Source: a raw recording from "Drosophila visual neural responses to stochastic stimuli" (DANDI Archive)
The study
The authors image neurons of the motion-detection circuit in the optic lobe of living flies viewing visual stimuli. They manipulate single cell types, mostly through ion channel expression, to ask how input timing sets the speed tuning of motion detection. Direction-selective T4 (light edges) and T5 (dark edges) compare signals from neighbouring points; T4 receives inhibition from Mi4 and the amacrine cell CT1.

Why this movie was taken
It is one of many recordings across genotypes, not chosen for what it shows. In this female fly, tetanus toxin blocks CT1's synaptic output. T4 and T5 carry GCaMP6f (brighter when calcium rises), imaged by two-photon at 930 nm. Left: fluorescence, fixed contrast. Right: dF/F against each pixel's 25th percentile in this clip, -42.9% (black) to +508.4% (white). The clip is raw frames 1-780 of 12762, four averaged per frame (about 0.31 s), 0 to 59.69 s at the stated 13 Hz; the header's 3 Hz is taken as an error. Stimulus identity and times, and scale, are not stored. Stored frames appear motion-corrected; 34 raw frames were moved back, so black margins and jumps can occur. Horizontal stripes or uniform flicker are probably stray stimulus light. No structures are labelled.

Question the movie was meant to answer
With CT1 output blocked, where and when does T4/T5 calcium change during the visual session?

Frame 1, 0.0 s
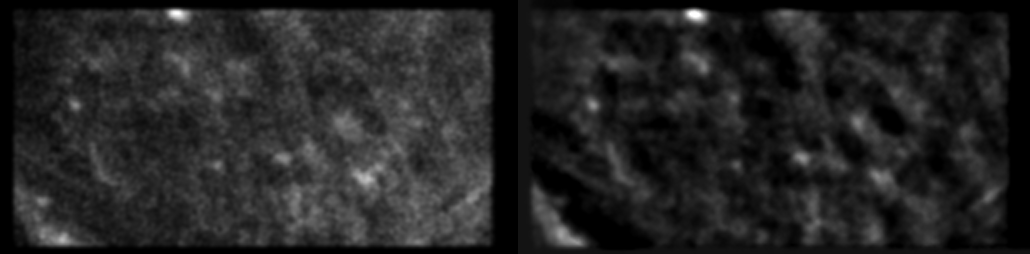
T4 and T5 neurons report calcium here through GCaMP6f, in the optic lobe of a living fly. From other work, T4 dendrites in the medulla and T5 dendrites in the lobula compare light signals from neighbouring points, and their axons end in four lobula plate layers, each preferring one direction of motion. T4 combines excitation with delayed inhibition from Mi4 and CT1, a single wide-field amacrine cell with one GABA-releasing terminal per column that behaves almost independently of the others [PMC5435463, PMC8371135]. CT1 also contacts T5, with more synapses than it makes on T4 [PMC6338461]. Tetanus toxin cleaves synaptobrevin, so CT1 should still receive signals but release little transmitter. The recording can therefore show how T4/T5 calcium behaves without that inhibition, although one genotype without a control cannot isolate CT1's contribution.

At the start, most T4/T5 neurites are near their low-activity level. The tissue is displaced in this frame by about 4% of the field's width, so dF/F compares each site with the baseline of different tissue, and the bright corner and border there are not evidence of raised calcium. With that displacement allowed for, a punctum on the corner-tissue side and a spot deep in the neuropil are only about 50 to 60% above their low levels, and the corner is not raised. The puncta are probably axon terminals or neurite segments, in an unidentified layer. Whether they reflect visual or spontaneous activity cannot be told from one frame.

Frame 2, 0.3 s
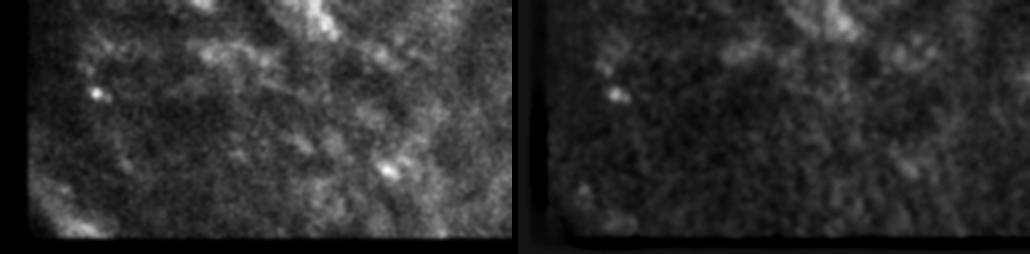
T4/T5 neurons at several separate places gain calcium together within about 0.3 s. The tissue has also shifted as a whole, which is fly movement or its correction, but the rises remain when each site is followed through the shift. An elongated patch near the upper border goes from about 27% to 220% above its low level, the punctum on the corner-tissue side from about 50% to 165%, and a spot deep in the neuropil from about 60% to 110%. That deep spot is rich in indicator at rest as well, so it looks brighter in fluorescence than in dF/F.

Many neurons have probably been depolarised almost at once, opening voltage-gated calcium channels in their neurites. A small change in focal depth could add to the upper patch, but would not readily raise scattered sites together while the corner tissue stays at its resting level. Nothing yet ties the activity to a stimulus or to the block of CT1 output.

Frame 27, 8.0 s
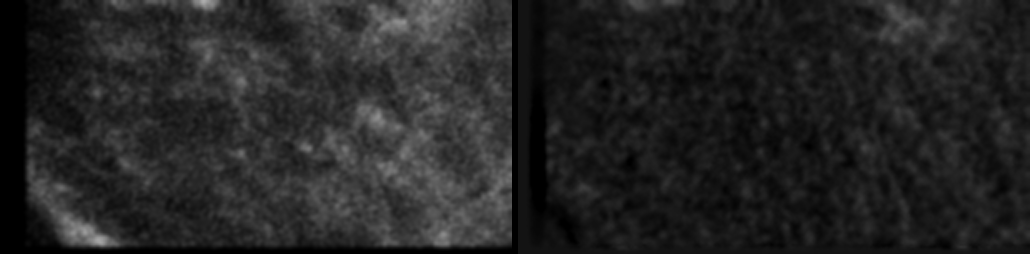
The T4/T5 neurites first complete a strong, short response and then settle over several seconds. The upper patch peaks at about 310% above its low level at 0.6 s and the deep spot at about 200% at 0.9 s, with diffuse neuropil around them rising too, so the strongest early activity lies away from the corner tissue. Both have halved by 1.2 to 1.5 s, close to the speed expected once input stops and pumps and exchangers clear calcium.

Other sites last longer. The punctum on the corner-tissue side stays at 100% or more until 1.8 s and fades gradually after that, and a broad group beside the upper patch holds about 75 to 90% until 4.6 s. Their longer signal suggests continued or repeated input. By 8.0 s nearly all of the neuropil is close to baseline, so blocking CT1 output does not lock these neurons in a high-calcium state; Mi4 inhibition may remain. The corner tissue does not change, arguing against a general loss of signal. Two other CT1-blocked flies also brighten within their first second, so onset of the scan light or display could be the trigger. Around 7.1 to 7.7 s the tissue is displaced, and apparent changes there are unreliable.

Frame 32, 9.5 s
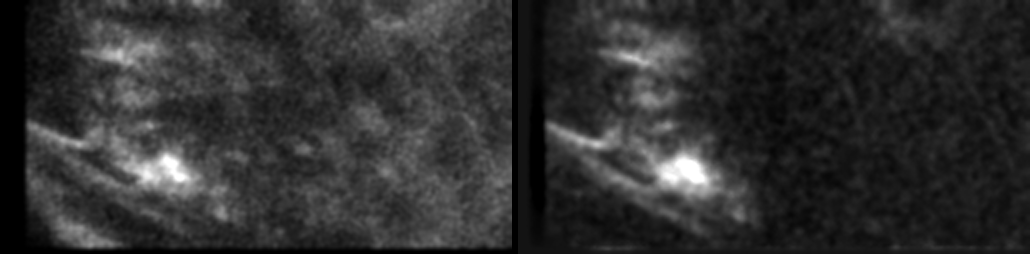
T4/T5 neurites on the corner-tissue side now begin a strong regional calcium rise, on the opposite side of the neuropil from the opening response. Activity stays weak and punctate until 8.9 s. By 9.2 s a cluster near the tissue border is about 225% above its low level, with thin processes bright beside it. By 9.5 s the cluster has doubled to about 475%, and separate patches further up the same side have joined. The corner tissue holds its position and brightness, so displacement or a focal shift does not explain the onset.

Voltage-gated calcium entry during depolarisation probably drives the rise. The staggered recruitment suits different neurons receiving input in turn, as when an edge crosses neighbouring receptive fields, better than calcium diffusing between sites. The thin processes may be axons feeding active terminals. Most other neuropil stays near baseline, so blocking CT1 output still permits spatially confined activity; Mi4 may help restrain the rest. In other flies of this dataset, including two genetic controls, T4/T5 activity also rises within the next few seconds, so a shared visual stimulus is a likely cause, although its timing is not stored.

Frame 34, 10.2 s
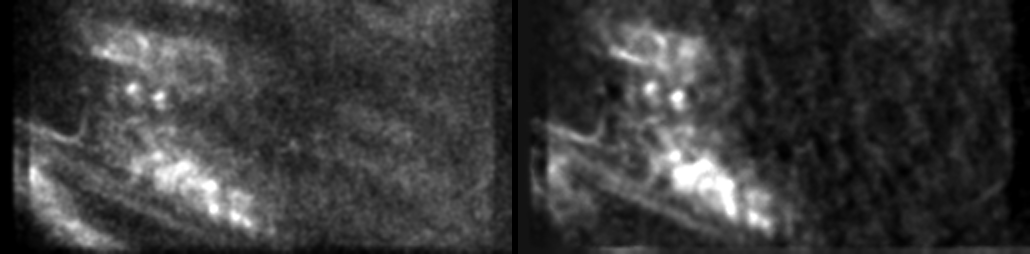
The calcium response now recruits more T4/T5 neurites along the same border. The faint spot beyond the first cluster's far end becomes bright by 9.8 s in both fluorescence and dF/F, and by 10.2 s the active band is longer and made up of several bright puncta. The bent thin process moves much less than the band lengthens, so tissue displacement alone does not account for this. Neighbouring neurons were probably depolarised in succession, each admitting calcium through its own channels. Successive visual input would fit, but the order could also reflect differing response delays.

The patches higher up brighten by 9.8 s too, then resolve into a ring and two compact puncta. This abrupt change in shape, with the corner tissue also brightening, suggests a shift in focal plane, so the 10.2 s pattern is less secure than the 9.8 s rise. The puncta could be terminals, and the ring a looping neurite or a cell body. Neuropil elsewhere stays near baseline, so the response remains regional despite blocked CT1 output.

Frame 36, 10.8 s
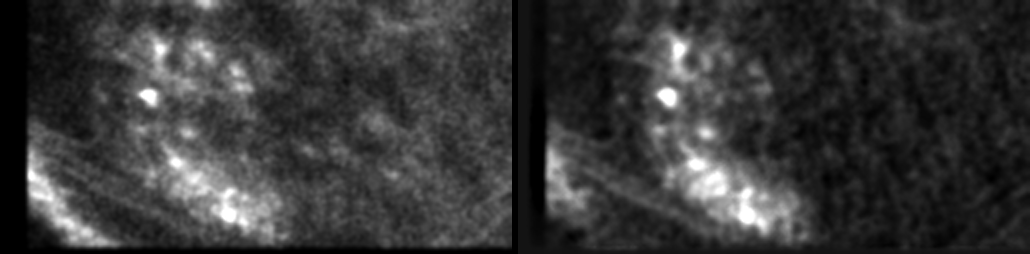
T4/T5 calcium is already shifting within this regional group, with the earliest neurites declining as others reach their peak. The upper patches that led the response fall from about 290% above their low level at 9.8 s to about 65% by 10.8 s, and the near end of the lower band falls from about 490% to 300%. Meanwhile the lower band further along climbs to about 440%, and one compact upper site, probably a terminal, to about 520%. Input has probably left the first neurons and reached their neighbours, so each site clears calcium in turn while the group as a whole stays bright.

The ring and bent process fade by 10.5 s, and the resting texture of quiet neuropil also changes around this time, so a shift in focal plane may sharpen some of these differences. The doubled margin at 10.2 s shows that displaced raw frames were averaged, so the two compact puncta seen then may partly be one site seen twice. Upper patches further from the corner tissue gain dF/F as well as fluorescence, reaching about 90% by 10.8 s, so they too are being recruited. Neuropil beyond them stays near baseline.

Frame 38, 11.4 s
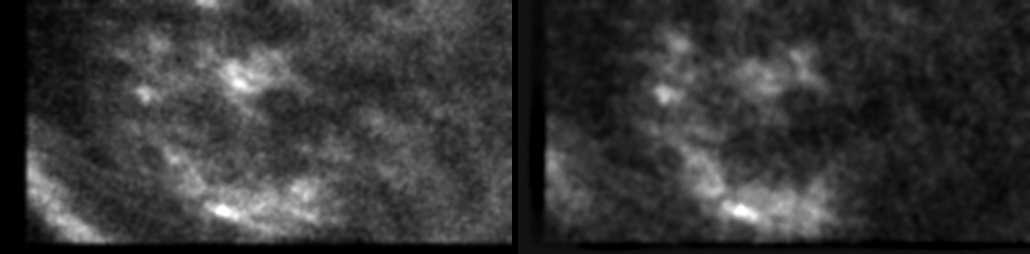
The T4/T5 calcium response is now moving across the neuropil: neurites further from the corner tissue rise while those active first decline. The lower band gains a faint patch beyond its far end at 11.1 s, and by 11.4 s that patch is about 190% above its low level in both measures, while the band's near end has fallen to about 150%. The upper group shifts the same way, with its compact site fading and more distant neurites reaching about 155%. The corner tissue barely moves, so simple sideways displacement does not explain this, although the smeared puncta at 11.4 s suggest some motion or focal change that may exaggerate the dimming.

The optic lobe neuropils are retinotopic [PMC5582866], so a stimulus crossing the visual field would be expected to depolarise T4/T5 neurons of neighbouring columns in turn, while calcium clears behind it. Another CT1-blocked fly shows a clear sweep across its own T4/T5 neurites at about 11.4 to 12.6 s, which favours a moving stimulus over unrelated spontaneous activity. This progression persists with CT1 output blocked.

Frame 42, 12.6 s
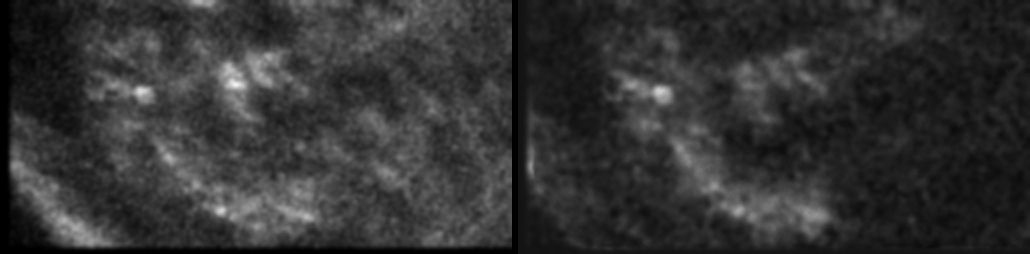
The T4/T5 response reaches the far end of its advance and then declines. By 11.7 s the lower band peaks furthest from the corner tissue, at about 240% above its low level in a cluster of puncta that are probably terminals, and the upper group peaks in oblique neurites at about 180%. Peak times therefore run in order, from 9.8 s at the near end to 11.7 s at the far end. A weak rise of about 75% further along the upper side at 12.0 s continues that order. By 12.6 s the far extension has fallen to about 105% and both groups are weaker. Excitation has probably passed on, letting calcium extrusion catch up, so blocking CT1 output does not prevent the response from ending.

The compact upper site falls more slowly and recovers slightly, from about 220% at 12.0 s to 300% at 12.3 s, when a thin process appears attached. It may have received renewed input, as a second direction or contrast would provide, or have re-entered focus. Sudden sharpening at 11.7 s with changing texture suggests some focal change, so exact shapes are less secure than the order of the peaks.

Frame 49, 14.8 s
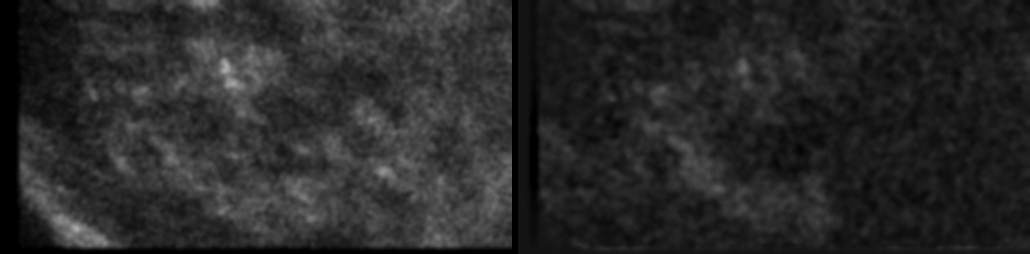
The T4/T5 response is ending, and the remaining neurites now lose calcium broadly in step. Between 12.6 and 14.2 s the lower band roughly halves at its near and far ends, falling faster in its middle, from about 200% to 70% above its low level, and the compact upper site, probably a terminal, falls from about 295% to 65%. The distant upper neurites are slower, still at about 85%. By 14.8 s all of these paths keep a moderate dF/F of roughly 50 to 90%. The near end of the band had already lost most of its peak calcium, so this shared phase is the end of a staggered recovery.

Excitation has probably weakened across the group, leaving pumps and exchangers to clear calcium. The remaining signal outlasts GCaMP6f's usual decay, so some input probably continues. The corner tissue dims in parallel, from about 45% to 13% above its low level. It lies beside the thin processes that brightened with the response and may contain T4/T5 cell bodies or axons that were active too, so it is not an independent check on signal loss. Blocking CT1 output still allows recovery, though without a matched control its speed cannot be judged.

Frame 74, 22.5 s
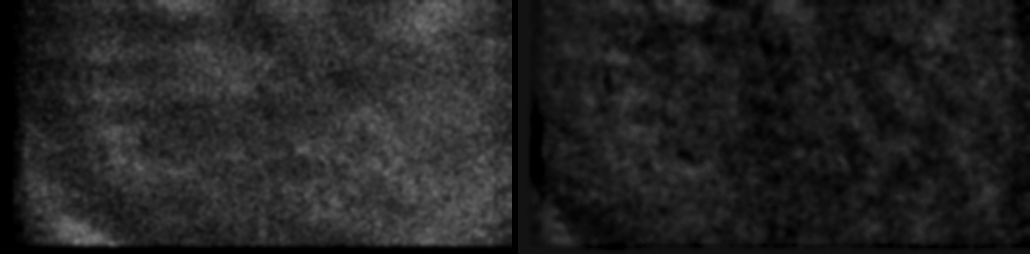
The T4/T5 neurites do not simply drift back to rest: they hold a weak plateau and then drop. From 15.1 to 16.6 s the upper group stays at about 65 to 75% above its low level and part of the lower band at about 55 to 80%, along the paths that were active before. The upper group then falls to about 25% by 17.2 s and the lower band to a similar level by 17.8 s, leaving only fragments near the band's near end, including a short curved process. By 20.0 to 21.2 s both are near baseline. A steady level followed by a drop is poorly explained by slow clearance or indicator decay, so these neurons probably kept receiving weak input until about 16.7 s. The resting patches that remain in fluorescence without dF/F are rich in indicator. With CT1 output blocked, the neurons can still return to a sustained low-calcium state.

At 22.2 s the tissue is displaced and at 22.5 s fine neurites blur. Sites on the corner-tissue side are about 40 to 50% above baseline at 22.5 s, a possible new onset that this frame alone cannot secure.

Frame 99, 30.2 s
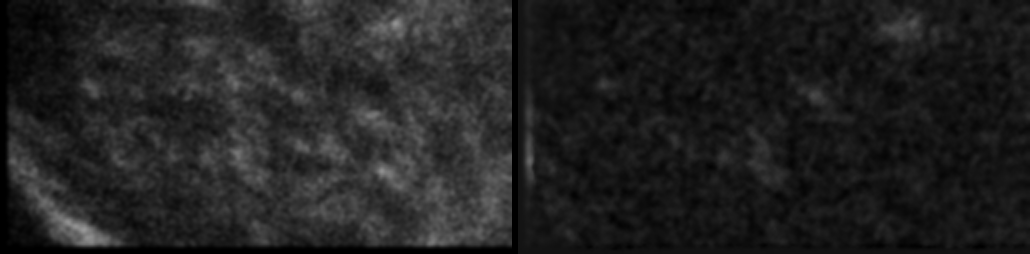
T4/T5 activity resumes as small, brief calcium rises that pass from one site to the next, broadly away from the corner tissue. At 22.8 s two weak groups of puncta are raised by up to about 50% on the corner-tissue side, where the tissue is back in register. By 23.7 to 24.0 s they have faded and a compact cluster further in is about 110% above its low level in both measures, while its surroundings stay at baseline. As it fades, a weak elongated patch near the far upper border rises from 25.5 s. At 27.1 s puncta brighten near the lower border, joined by central puncta at 27.7 s, and a spot in the corner tissue flickers at about 28 s. These largely fade by 28.9 s; a few weak central sites and the far upper patch remain at 30.2 s.

Small sets of neurons are probably depolarised in turn, and the order suits a stimulus crossing the visual field that drives this group only weakly. Another CT1-blocked fly shows a weak sweep in the same sense at about 23.4 to 26 s. The widespread dF/F pattern at 24.9 to 25.2 s reflects tissue displacement. With CT1 output blocked, activity remains confined and brief.

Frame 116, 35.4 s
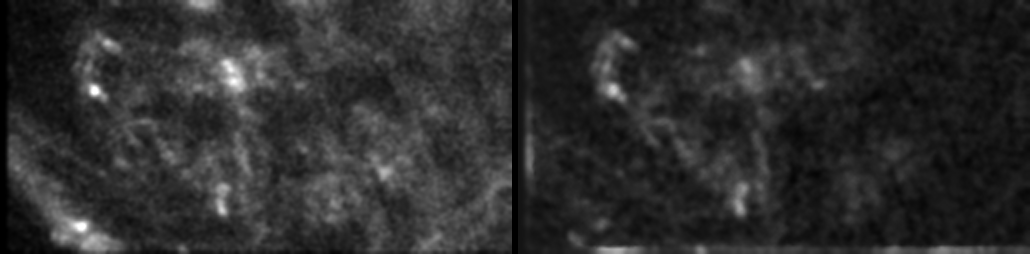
A second regional T4/T5 calcium response on this side is building after a near-silent pause. The weak central sites fade by 31.1 s, when a small curved process brightens briefly, and activity is minimal at 32.0 to 32.3 s. By 32.9 s a hooked process on the corner-tissue side is bright, its lower end about 170% above its low level, where a faint punctum already lay at 30.2 s. It stays bright, reaching about 255% at 33.5 s, while nothing near it follows for almost two seconds. From 34.8 s a separate group deeper in the neuropil rises: a central cluster reaches about 165% at 35.1 s, and a compact lower site about 150% by 35.4 s, with thin processes running toward it.

Fresh excitation has probably depolarised these two sets of neurons independently, admitting calcium into terminals and connecting neurites. The hook may belong to neurons with a different preferred direction or contrast from the deeper group. The corner tissue also gains a bright spot from 33.2 s, but the resting texture of quiet neuropil does not change, so a focal shift is not needed to explain either. With CT1 output blocked, these neurons can still respond after silence.

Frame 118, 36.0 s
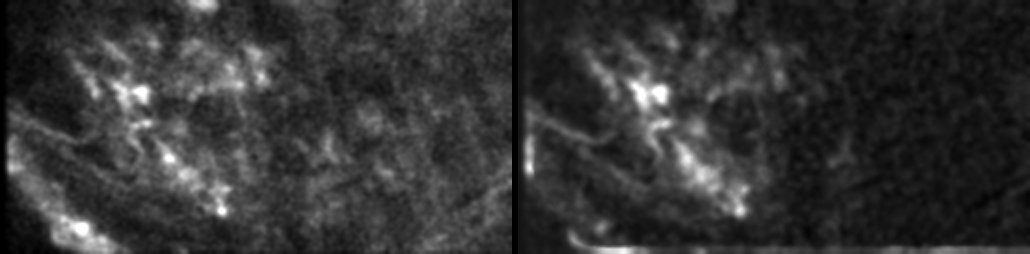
The second T4/T5 response now becomes strong and moves toward the corner tissue, the reverse of the advance at 9.2 to 11.7 s. The deeper central cluster is already past its 35.1 s peak, down from about 165% to 117% above its low level, while neurites nearer the corner tissue climb. An oblique band fills in from the compact lower site toward the hook, its near part going from about 40% at 35.4 s to 230% at 36.0 s. The cluster inside the hook becomes two intense compact spots, probably terminals, at about 380%. All are bright in both measures, and long thin processes toward the tissue border emerge, perhaps axons carrying the same excitation.

Neighbouring neurons were probably depolarised in quick succession, opening calcium channels at each site. A stimulus moving the opposite way would reverse the order across a retinotopic array, and another CT1-blocked fly shows a sweep in this reverse sense at about 33 to 35 s. The hook gives way to several oblique neurites as its surroundings brighten, but the texture of quiet neuropil holds steady, so a focal shift is not evident. Most deeper neuropil stays near baseline, apart from a weak patch, so activity remains regional with CT1 output blocked.

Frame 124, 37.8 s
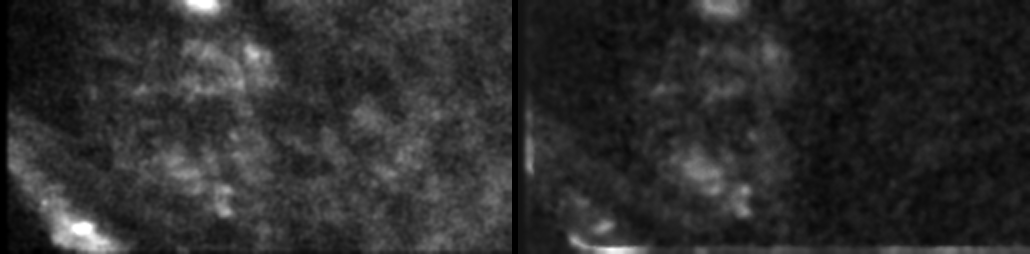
The second T4/T5 response peaks at about 36.3 s and then declines at different rates in different neurites. The compact upper site falls fastest, from about 430% above its low level to 165% by 37.2 s and 80% by 37.8 s, and the hook empties between 36.6 and 37.2 s. The near part of the lower band halves only by 38.2 s and its far end is slower still, at about 155% at 37.8 s. Excitation has probably left the hook and compact site abruptly, so pumps clear them at near the indicator's own speed, while the lower band keeps some input.

A site cut by the upper tissue border behaves differently. It climbs from about 100% at 36.0 s to nearly 190% at 37.8 s while everything else falls, so some neurites are still being excited, or their calcium is cleared very slowly. The corner tissue also stays raised by about 80 to 110%, so it probably takes part in the response. A weak patch deeper in the neuropil persists to 36.6 s, then fades. The texture of quiet neuropil does not change, so the decline does not need a focal shift. With CT1 output blocked, responses can still end, quickly in some neurites.

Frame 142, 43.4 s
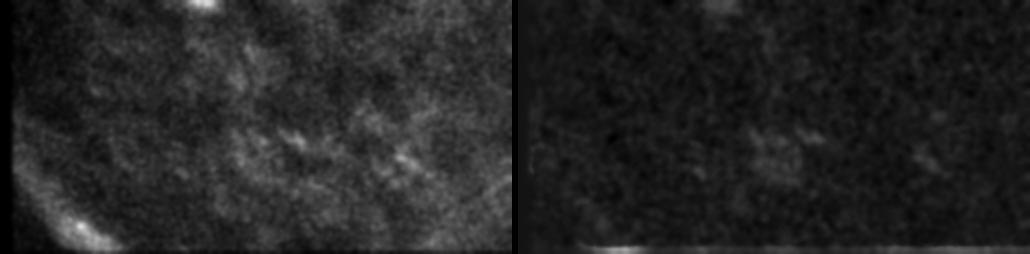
The second T4/T5 response dies away slowly, and weak calcium signals then appear at sites deeper in the neuropil. The lower band keeps about 80% at 38.8 s and the compact lower site about 115%; by 39.7 s mainly the lower site stands out, and by 40.9 s both are below about 40%. These neurites therefore have a tail of several seconds, longer than GCaMP6f usually needs, from weak continued input or slow clearance. The site at the upper border lasts longest, still about 120% at 40.9 s and halved only at 43.4 s, so recovery differs greatly between neurites.

From 41.5 s a site far from the corner tissue brightens faintly. At 42.5 s it is clearer, and a short central process has joined it; by 43.4 s the central signal is a broader patch, about 25% above its low level, with an adjoining neurite, while the far site weakens. Different neurons probably receive modest input at different times, visual or spontaneous. The corner tissue has dimmed with the response it shared. With CT1 output blocked, activity is again weak and local.

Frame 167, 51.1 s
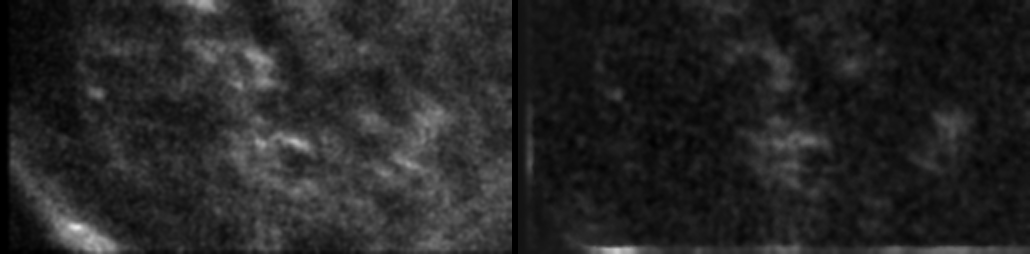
One group of T4/T5 neurites stays active throughout this interval while other groups come and go around it. The central patch sharpens into a partial ring of puncta by 44.6 s and holds about 25 to 50% above its low level in every frame to 51.1 s, far outlasting GCaMP6f's usual decay. Continued or repeated input probably sustains it, since the texture of the neuropil shows no matching focal drift.

By contrast, an oblique cluster near the upper border switches on at 44.6 s, peaks at about 120% at 44.9 s and is nearly gone by 46.5 s. The hook on the corner-tissue side then brightens from 47.7 s, peaks at about 215% at 48.3 s, again strongest at its lower end, and flickers down to about 50% by 51.1 s. Its recurrence in the same shape supports real activity at 32.9 s, but this time no strong response follows beside it, so the hook is not a reliable trigger. The far site returns from 49.5 s, and curved upper-central neurites begin to rise by 51.1 s. With CT1 output blocked, separate groups can still be active at different times.

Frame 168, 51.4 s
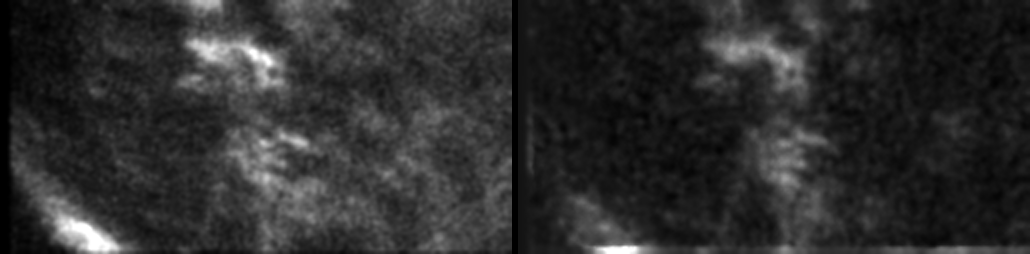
A column of T4/T5 neurites becomes strongly active within about 0.3 s. The curved upper-central neurites, only beginning to rise at 51.1 s, join a bright stretch reaching toward the corner-tissue side to form a continuous arch, whose outer part goes from about 15% to 85% above its low level. The central patch responds in the same frame, more than doubling from about 50% to 115%, and neurites below it rise from about 30% to 95%. Neurites of many neighbouring neurons were probably depolarised almost together, opening voltage-gated calcium channels along them. This synchrony differs from the site-by-site advance of the earlier regional responses, and would suit a flash or an edge lying along the column.

The corner tissue brightens too, from about 30% to 100%. It has risen with earlier strong responses, and the texture of quiet neuropil does not change here, so it probably contains T4/T5 cell bodies or axons that share the activity; a focal shift is not evident. The far site fades at the same time. With CT1 output blocked, strong activity can still be confined to one part of the neuropil.

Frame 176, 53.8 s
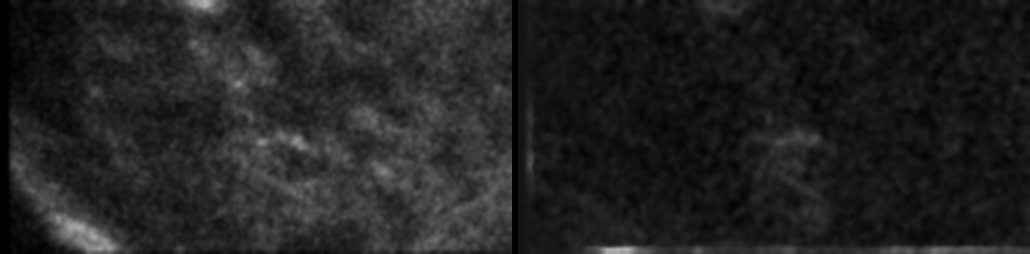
The arch of T4/T5 neurites peaks and then empties of calcium within about a second, while the central patch declines more slowly. At 51.7 s the arch resolves into intense puncta, with a separate small patch below its corner-tissue end, and the central patch peaks with it at about 125% above its low level. The arch's outer part halves by 52.3 s and reaches baseline by 52.9 s, with only a trace of the inner limb left at 52.6 s. The central patch and the corner tissue both halve by 52.9 s. The central partial ring is still visible at 53.5 s and faint by 53.8 s, so its long plateau is ending.

Input to the arch probably stopped abruptly, letting extrusion dominate, while the central neurons kept some excitation. The texture of quiet neuropil stays the same, and the ring keeps its shape, so focus does not explain the fall. The arch leaves no clear tail, which weakens slow clearance as a general explanation for earlier tails. With CT1 output blocked, neighbouring groups can recover at different rates.

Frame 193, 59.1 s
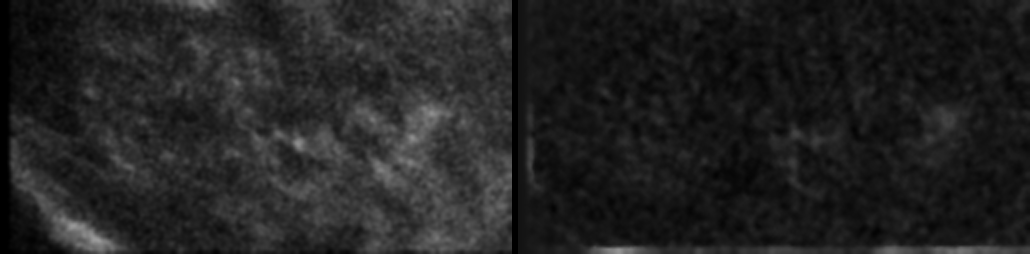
T4/T5 activity falls almost to baseline and then returns weakly in three separate groups. The central partial ring fades until it is near baseline by 55.4 s, with only traces of its outline, but its dF/F rises again from 56.6 s and peaks near 57.2 s at about 25% above its low level, in a similar shape. The same neurites were therefore probably re-excited, after their long plateau had ended.

A small looped patch on the corner-tissue side also appears at 56.6 s, strengthens by 58.2 s and is gone by 59.1 s. Meanwhile a diffuse group far from the corner tissue rises at 58.2 s and persists at 59.1 s in both measures, beside patches that are bright in fluorescence but not in dF/F, so abundant indicator alone does not explain it.

The staggered timing suggests separate modest inputs, visual or spontaneous. The corner tissue stays at rest and the tissue holds its position, so focus or displacement is unlikely to produce these rises. With CT1 output blocked, weak activity remains local and recurrent.

